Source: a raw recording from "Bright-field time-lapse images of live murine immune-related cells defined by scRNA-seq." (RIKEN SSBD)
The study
The depositors filmed single live mouse cells in bright field, then isolated each with an automated cell picker and assigned its type by single-cell RNA sequencing. One set covers three cell lines (T cell, leukemia, hematopoietic progenitor); the other covers primary peripheral blood mononuclear cells (CD4+ T, CD8+ T and B cells).

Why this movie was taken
It is one of many recordings in a collection pairing label-free movies with sequencing-defined cell types, and was not chosen for any event. The cell is a primary blood B cell. No treatment, stimulus or control is recorded; medium, temperature and substrate are unknown. Imaging: Nikon Ti2-E, 20x objective, one focal plane, 30 frames 1 min apart (0 to 29 min). Grey levels are optical contrast, depend on focus and report no marker. The field is a 32 x 32 µm crop, enlarged 4x to 400 x 400 pixels (0.08 µm per pixel), with fixed contrast and no frames dropped or averaged. The crop seems to be re-centred on the cell in each frame (inferred), so travel across the dish cannot be measured. Any other cell in view is of unknown type.

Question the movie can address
Do the cell's outline, size, internal texture or optical contrast change over 29 min, and if so, when and how?

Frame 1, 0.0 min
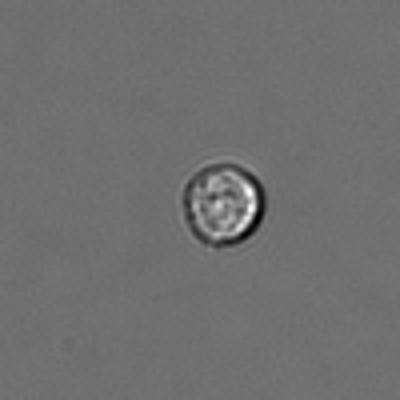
This is a single mouse blood B cell, identified afterwards by its own transcriptome. A circulating B cell is mostly nucleus, with condensed chromatin inside a thin shell of cytoplasm that holds a few mitochondria and little secretory membrane. Beneath the plasma membrane, a contractile actin cortex, tied to the membrane by ezrin-family linkers, keeps the cell round; in other work, chemokine or antigen-receptor signalling remodels this cortex so that the cell polarises, crawls or spreads. With no stimulus recorded, the movie asks whether the cell's shape, volume or internal organisation changes by itself over 29 min.

At the start the cell is compact and nearly round, about 6.5 µm across, as expected of a small, resting lymphocyte. It has no lamellipodium, uropod or large bleb, so its cortical tension appears roughly even; a slight corner on the lower margin could be a small protrusion or a membrane fold. The sharp refractile rim suggests an intact cell denser than its medium, though it does not prove viability. The mottled interior probably combines clumped chromatin with overlying organelles, which bright field cannot separate. The heavier rim on one side may reflect tilt or illumination and is not evidence of polarity.

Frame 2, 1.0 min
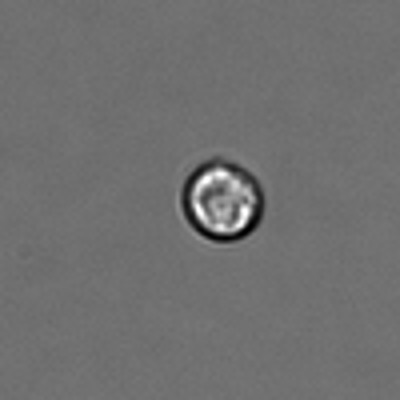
The B cell keeps its size but is no longer quite round, so its cortical tension has probably become slightly uneven within a minute. Its diameter stays near 6.5 µm, while the outline is drawn out to an axis ratio of about 1.09, with a flatter upper right flank. The small corner on the lower margin is gone, and a nub about 0.3 µm high now sits on the upper margin. This could be one fold retracting and another forming, since actin-based microvilli and ruffles turn over in seconds to minutes in other lymphocytes.

A loosely attached, slightly non-spherical cell rolling would also explain the change. A simple in-plane turn fits poorly, because the nub and the weakest part of the rim would need different rotations. The mottled centre is rearranged too, which probably reflects rolling, organelle movement or both, rather than rapid chromatin remodelling. The stronger, more even rim could come from a small focus change. Because the weak part of the rim has moved, fixed illumination alone no longer explains the asymmetry noted earlier.

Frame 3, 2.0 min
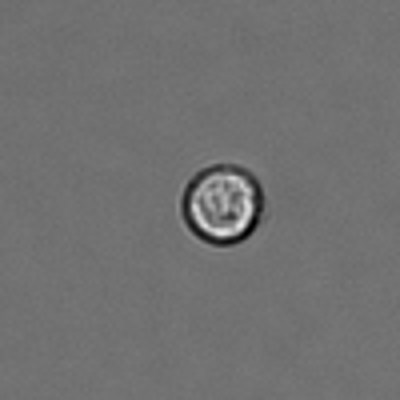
The B cell rounds up again while keeping its size, about 6.5 µm across, so the drawn-out shape of a minute ago was passing; fine surface features meanwhile continue to appear and disappear. The axis ratio falls back to about 1.02. The nub on the upper margin is gone, leaving only a faint break in the rim there, and a shallow notch with a slight fuzzy extension now interrupts the right margin. None of these features has lasted from one frame to the next, as expected of short-lived microvilli or folds, or of a rolling cell bringing different surface into focus. They show no build-up toward a stable leading edge.

The interior has reorganised again: pale streaks and a compact dark patch below centre replace the earlier pattern. The whole cell turning, or its nucleus and organelles shifting within it, is more likely than chromatin remodelling this quickly. The inner bright band is also dimmer, which a small focus change could explain, so it is not evidence of swelling or lost cell density.

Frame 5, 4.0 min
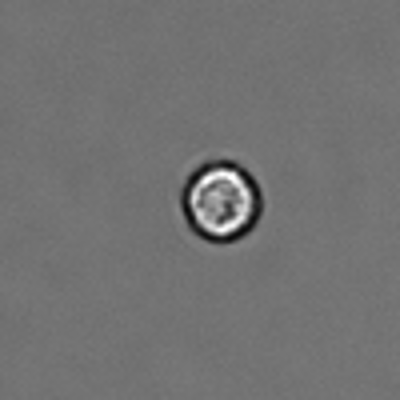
The B cell pushes out a broad, low bulge and takes it back, both within two minutes, so its cortex is yielding locally and recovering. At 3 min the bulge sits on the upper right flank, about 2 µm wide at half height, and stands roughly 0.3 µm beyond the rounded contour. The rim over it is weak. It lies some 2 µm around the margin from the notch and fuzzy edge of a minute earlier, so it cannot be taken as the same structure growing. By 4 min the margin has closed over it and the cell is again about 6.5 µm across, with slightly angular sides.

A small bleb fits, in which pressure lifts membrane from weakened cortex until new actin and myosin pull it back (mechanism in other cells: PMC3989058). A short-lived ruffle, or rolling that turned the bulge out of profile, is also possible. It did not develop into a persistent front. The mottling is now more central inside a brighter band, perhaps from the cell rounding up or a focus change.

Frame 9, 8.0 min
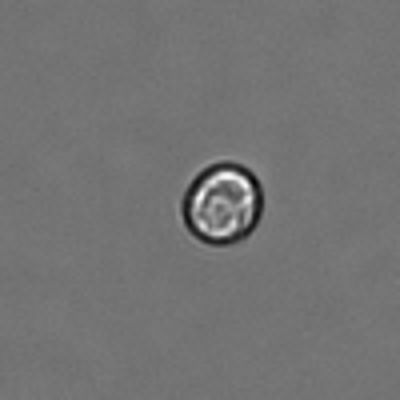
The B cell stays compact while its cortex keeps making and removing small surface structures, and by 8 min it has become slightly oval. It is still about 6.5 µm across, so there is no sign of swelling or shrinkage. At 5 min a small fuzzy fold, about 0.2 µm high, roughens the lower left margin and is gone by 6 min, when the rim along the top becomes weak. At 7 min a nub of similar height with a notch beside it interrupts that upper margin, then both are gone a minute later. That quick turnover again fits microvilli, a small ruffle or a minor bleb, and nothing matures into a leading edge.

The mild elongation at 8 min, an axis ratio of about 1.10, could mean that cortical tension has become uneven, or that a slightly non-spherical cell has turned to show its longer profile. One frame cannot establish polarisation.

Inside, dark bands at 6 min give way by 8 min to an arc beside a ring-like patch. Such continual rearrangement still favours turning of the cell or its nucleus, plus organelle movement, over chromatin remodelling; the ring cannot be identified in bright field.

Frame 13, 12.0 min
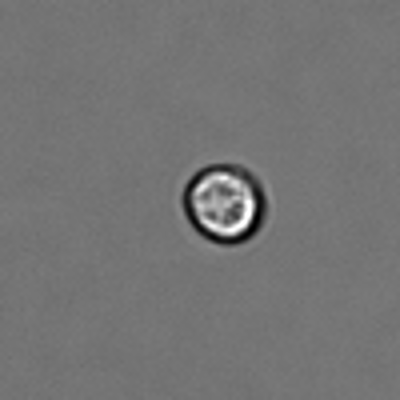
The B cell rounds up again within a minute, by 9 min, and then deforms in a new direction, so the oval shape at 8 min was a passing state and not the start of polarisation. Its cortex probably evened out its tension and then became uneven again. The margin is almost a perfect circle at 10 min, slightly pointed at its lower edge at 11 min, and by 12 min the cell is mildly drawn out, with an axis ratio of about 1.08, nearly at right angles to its long axis at 8 min. A rolling, slightly non-spherical cell could produce the same sequence. The diameter stays near 6.5 µm, giving no sign of a volume change.

At 12 min the upper right flank is blurred and weaker, close to where the bulge arose at 3 min. This could be a new ruffle or a shallow bleb, but possible rolling prevents calling it the same patch of cortex.

Inside, the fairly even centre at 10 min gives way to several dark patches around a paler middle. They resemble the clumped heterochromatin of a resting lymphocyte, though overlying organelles or focus could also create them.

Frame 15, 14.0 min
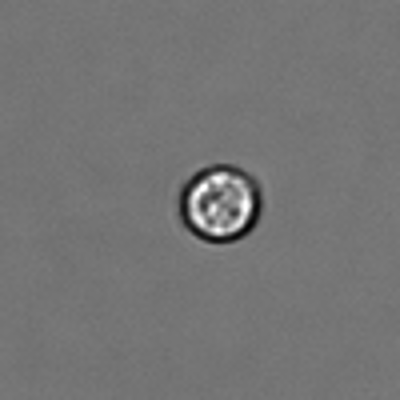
The B cell relaxes from its drawn-out shape to a nearly circular outline by 13 min, but by 14 min it is out of round again without building a front. Elastic and contractile recovery under actomyosin tension could restore the circle within a minute, though a slightly non-spherical cell turning end-on would look the same. At 14 min the cell is wider than tall, with an axis ratio of about 1.07 and a low, angular shoulder on the upper right. Its diameter stays near 6.5 µm, giving no sign of a volume change.

The blurred upper right flank is sharper at 13 min, which fits a small ruffle or bleb being taken back, but the rim over the new shoulder at 14 min is distinctly weak. Recurrence on that side could mean a persistently soft patch of cortex; if the cell is rolling, however, different cortex faces that way each time. The rim along the top and upper right has also been weaker than elsewhere on average since the start, so part of this weakness may be optical.

Inside, dark patches still surround a paler middle at 13 min, so that arrangement was not a one-frame focus artefact. By 14 min they have regrouped on either side of centre, probably as the nucleus or whole cell turned.

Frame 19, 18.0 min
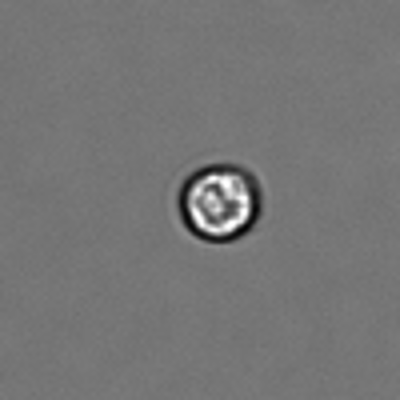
The B cell keeps deforming for several minutes, mostly along its right side, but its outline rounds up completely in between and it does not polarise. At 15 min the outline is angular on the right, with a blunt corner on the opposite left side as well. At 16 min the right side is flattened above a nub at the lower right, about 0.3 to 0.4 µm high; by 17 min the nub is gone and the cell is almost a perfect circle. The interior hardly moves between 16 and 17 min, so a roll explains this poorly, and retraction of a small ruffle, fold or bleb by the actomyosin cortex is more likely. At 18 min the upper right is slightly squared and the top flatter. Diameter stays near 6.5 µm, so there is no sign of swelling or shrinkage.

A finely mottled zone just inside the right flank is what truly persists, from 16 to 18 min. It could be membrane folds above or below focus, or organelles in a thicker pocket of cytoplasm. Its persistence argues against continuous free rolling here. From 17 to 18 min the interior and this zone shift together by roughly 20 degrees counter-clockwise, as a cell rocking in place would show.

Deeper inside, dark patches give way by 18 min to an incomplete ring around a paler middle, probably through nuclear turning or organelle movement; bright field cannot show whether it is a nuclear outline.

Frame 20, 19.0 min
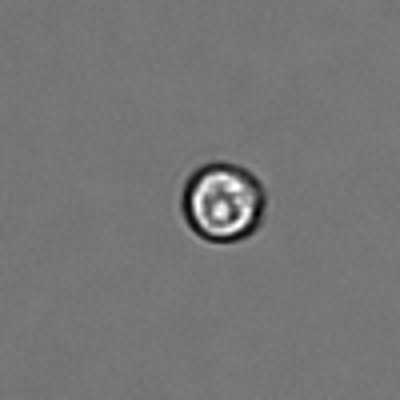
The B cell keeps its right flank active for another minute, drawing it into a blunt corner while the rest of the outline stays fairly round. The upper right margin slopes more straight toward this corner, and the rim beside it is weak and uneven. A local ruffle or shallow bleb on softer cortex would explain this. The diameter is still about 6.5 µm and no leading edge forms.

The mottled zone persists but sits lower on the flank, and the dark patch beside it has moved the same way around the cell, roughly 20 to 30 degrees clockwise. This reverses the small turn seen at 18 min. The cell, or its contents, may therefore be rocking slightly in plane, carrying the mottled pocket along. That supports a real structure over an optical effect.

Turning alone does not explain the centre, where the elongated pale middle is now one compact bright spot within a dark arc. Tilt, organelle movement or focus could contribute; the spot cannot be called a nucleolus or vacuole.

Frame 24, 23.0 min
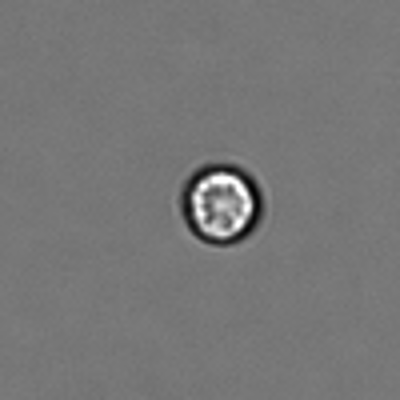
The B cell takes down the irregularities on its right flank and smooths its outline, so several minutes of intermittent activity there ended without polarisation. At 20 min it is at its most deformed in this stretch: flattened along the top and upper right, wider than tall with an axis ratio of about 1.08, with its mottled pocket still present and a faint wisp about 0.3 µm high on the lower margin, perhaps a microvillus or small fold. By 21 min pocket and wisp are gone and the margin is smooth, though still slightly oval at about 1.06, as expected if ruffles or a shallow bleb were retracted under actomyosin tension. A roll that carried the pocket out of view would look similar, and the interior pattern does change almost completely in that minute.

At 22 min the opposite, upper left flank weakens and turns grey inside the rim, then largely recovers by 23 min, when the cell is nearly round. This could be new local activity or the old pocket turned into view. The pocket moved back up the flank at 20 min, so the clockwise turn at 19 min was at most part of a rocking motion.

Diameter stays near 6.5 µm. Dark patches again surround a paler middle at 23 min, the same kind of pattern as at 13 min but with the patches in different places, which fits clumped chromatin seen from different angles, though organelles or focus could contribute.

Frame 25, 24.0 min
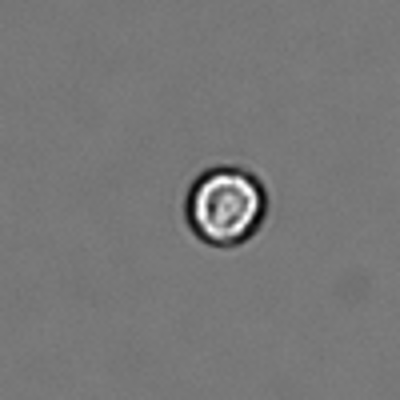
The B cell keeps its overall shape but its margin becomes locally uneven again within a minute. Its lower right side flattens, a very shallow dent appears just right of the top, and the rim along the bottom becomes weak, so cortical tension has probably become uneven in small patches. Small folds, or the base of a low ruffle or bleb, could make these features, although a slightly non-spherical cell that has turned would show a similar profile. Its axis ratio stays near 1.04 and its diameter near 6.5 µm, and no front forms, so this is another modest change without any sign of a volume change.

Inside, the separate dark patches at 23 min have become a more continuous ring, darkest on the left and lower right, around a pale, elongated middle. It recalls the incomplete ring at 18 min only in general form; the details do not match under any in-plane rotation, so it need not be the same arrangement seen again. A tilt of the nucleus or a small focus change could merge the patches and sharpen the bright inner band, so the ring is not evidence that chromatin has reorganised.

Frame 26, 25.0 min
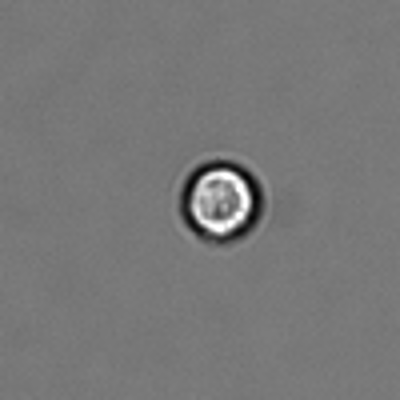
The B cell smooths out the shallow dent near its top and most of the flattening at its lower right, and is overall almost a perfect circle, yet its lower margin stays disturbed. The rim weakness that appeared at the bottom a minute ago continues and now reaches the lower left, where the edge is ragged beside a blunt point at the bottom. A small ruffle, cluster of folds or shallow bleb would look like this; a tiny nub at the top could be a microvillus. A cell that has tilted could show the same change. Diameter stays near 6.5 µm, giving no sign of a volume change, and the lower activity has so far lasted about a minute.

Inside, the dark ring has broken into finer mottling, with patches above and below centre and a small bright spot beside the lower one. So rapid a loss supports a changed view of the nucleus and organelles over chromatin remodelling; the wider outer halo suggests that focus also shifted.

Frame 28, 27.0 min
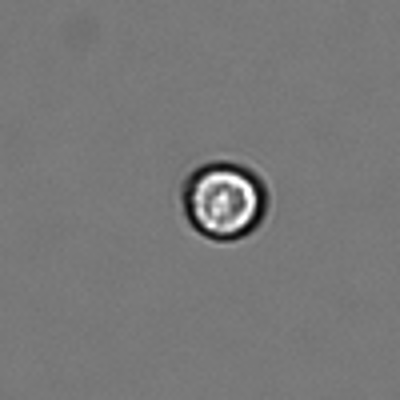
The B cell smooths its ragged lower margin by 26 min, but the rim there is still weak and recovers only by 27 min, so this activity lasted two to three minutes. The smoothing is better evidence for real cortical remodelling than most: the dark patch above centre and the pale area left of it stay nearly in place from 25 to 26 min while the edge changes. A cell that had rolled would have shifted both, so the tilt I offered at 25 min now looks less likely. Actin and myosin probably pulled in a small ruffle, fold or shallow bleb. At the same time the cell goes from a circle to wider than tall, flattened on the upper right, with an axis ratio of about 1.08; with the interior so still, this too is probably a true change of shape.

By 27 min the widening reaches about 1.10, matching the ovals at 8 and 12 min, as a soft, weakly rimmed shoulder rises on the upper left flank to roughly a third of a micron beyond a circle. A broad ruffle or shallow bleb would fit. Its diameter remains near 6.5 µm, and no front forms.

The interior changes more in this second minute, when a dark ring around a pale, elongated middle appears. Nuclear or whole-cell rocking, or a shift in focal depth, could produce it, so the shoulder could partly be tilt.

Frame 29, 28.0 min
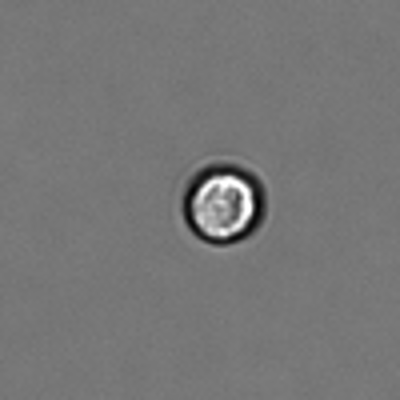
The B cell smooths its left flank within a minute and evens out its faint widening, so this deformation too passes without polarisation. Retraction of a small fold or ruffle by the actomyosin cortex would explain it. The upper right margin is now softer and slightly broader, perhaps from a low ruffle or a tilt of the cell. Diameter stays near 6.5 µm, with no sign of a volume change.

Inside, the dark ring opens: its right side persists, but a pale wedge splits it at the top, and the lower left periphery turns grey and finely mottled. This resembles the pocket seen on the right flank at 16 to 20 min, so the same organelle-rich or folded region may have come back into view, though its identity cannot be traced. The small bright spot at the lower left edge may have shifted to the bottom, but the right side hardly moves, so tilt or internal movement fits better than a simple in-plane turn.

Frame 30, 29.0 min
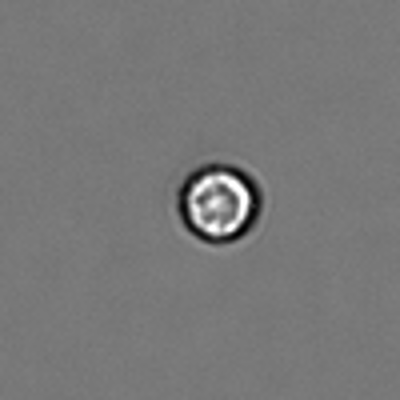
The B cell ends the recording as compact as it began, about 6.5 µm across, with its cortex still making only small local changes. The softness on its upper right margin has gone, while a slight nub roughens the left flank, the lower left side flattens and a tiny break marks the right rim. Short-lived microvilli or folds under uneven actomyosin tension would explain these, although a tilted cell could too.

Inside, the mottled lower left pocket is replaced by separate dark patches around a bright middle, a pattern of the same kind as at 13 and 23 min. The individual patches do not line up with the earlier ones, so this favours a changing view of a rocking cell or nucleus, or a focal shift, over lasting chromatin reorganisation, without proving a return to one orientation.

Over 29 min, outline and texture fluctuate from minute to minute, but no deformation matures into a leading edge and size shows no trend. Optical contrast does have a trend: the inner bright band averages about a fifth stronger in the last ten minutes than in the first ten. With size steady, a slow change of focus or of the cell's height is the simplest reading, and a change in refractive index cannot be excluded. The behaviour fits a resting lymphocyte with an active, tensed cortex; without a control or marker, its activation state remains untested.

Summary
A circulating B cell keeps its nucleus-filled body compact by holding an actomyosin cortex under tension beneath the plasma membrane. Local weakening or actin assembly can raise blebs, folds or microvilli, and contraction takes them back. This molecular account comes from other work; the movie has no marker.

The cell stayed about 6.5 µm across for 29 min while its outline fluctuated between nearly circular and mildly oval. It was drawn out by about 8 to 10% at 1, 8, 12, 20 and 26 to 27 min, along differing axes, and returned to an almost perfect circle at 10, 17 and 25 min. A bulge about 0.3 µm high and 2 µm wide rose on one flank at 3 min and was gone by 4 min; a nub of similar height came and went at 16 min, and a soft shoulder at 27 min. From 14 to 20 min the right side was repeatedly irregular, but not continuously. The lower rim weakened at 24 min, turned ragged at 25, was smooth at 26 and fully restored at 27. No leading edge or uropod formed. Internal patches and rings rearranged, probably through rocking of the cell or nucleus, organelle movement or focal shifts.

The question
The movie answers partly. Outline clearly changes, in small reversible episodes lasting one to a few minutes: 1 to 2, 3 to 4, 8 to 9, 12 to 13, 14 to 21 and 24 to 28 min. Projected size shows no trend between 0 and 29 min, but one focal plane cannot measure volume, and small changes could be missed. Internal texture changes almost every minute; views with patches around a pale centre recur at 13, 23 and 29 min, but the patches do not line up, so neither lasting reorganisation nor a return to one orientation is shown. Contrast rises gradually: the inner bright band is lowest at 0 min and averages about a fifth stronger over the last ten minutes than the first ten. Other cells of the collection, imaged the same way, also drift, some up and one down, so focus or settling is the likely cause, though it is unproved. Cortical remodelling is the likely cause of shape change, best supported at 16 to 17 and 25 to 26 min, when the outline changed while the interior stayed almost still; rolling explains other episodes equally well. Another B cell of the collection elongated to a ratio of about 1.5 and formed a tail-like process, so this imaging can detect polarisation, and this cell did not show it.

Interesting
1. The right side deformed repeatedly from 14 to 20 min, with a mottled pocket inside it from 16 to 20 min, yet the outline was circular at 17 min. This could be a soft cortical patch beside an organelle-rich pocket, or an abortive attempt to polarise. I am moderately sure the pocket is real, but unsure of its cause. Membrane, F-actin and mitochondrial dyes in fast 3D imaging would test it, with and without the chemokine CXCL13.

2. The 3 min bulge retracted within about a minute, as a bleb would. I am fairly sure of the bulge, although it spans only about one original camera pixel in height, and much less of its mechanism. Imaging every second at higher magnification with Lifeact and a membrane dye would show whether membrane lifts before actin arrives; myosin inhibition should reduce blebs more than actin-driven ruffles.

3. The cell or its contents seem to rock: the pattern turned about 20 degrees one way from 17 to 18 min, and its outer part turned a similar angle back by 19 min. My confidence is low to moderate, because the deep centre did not follow the return and focus can mimic some of this. Tracking labelled chromatin and surface beads together in 3D would separate nuclear turning, cell rolling and focal drift.

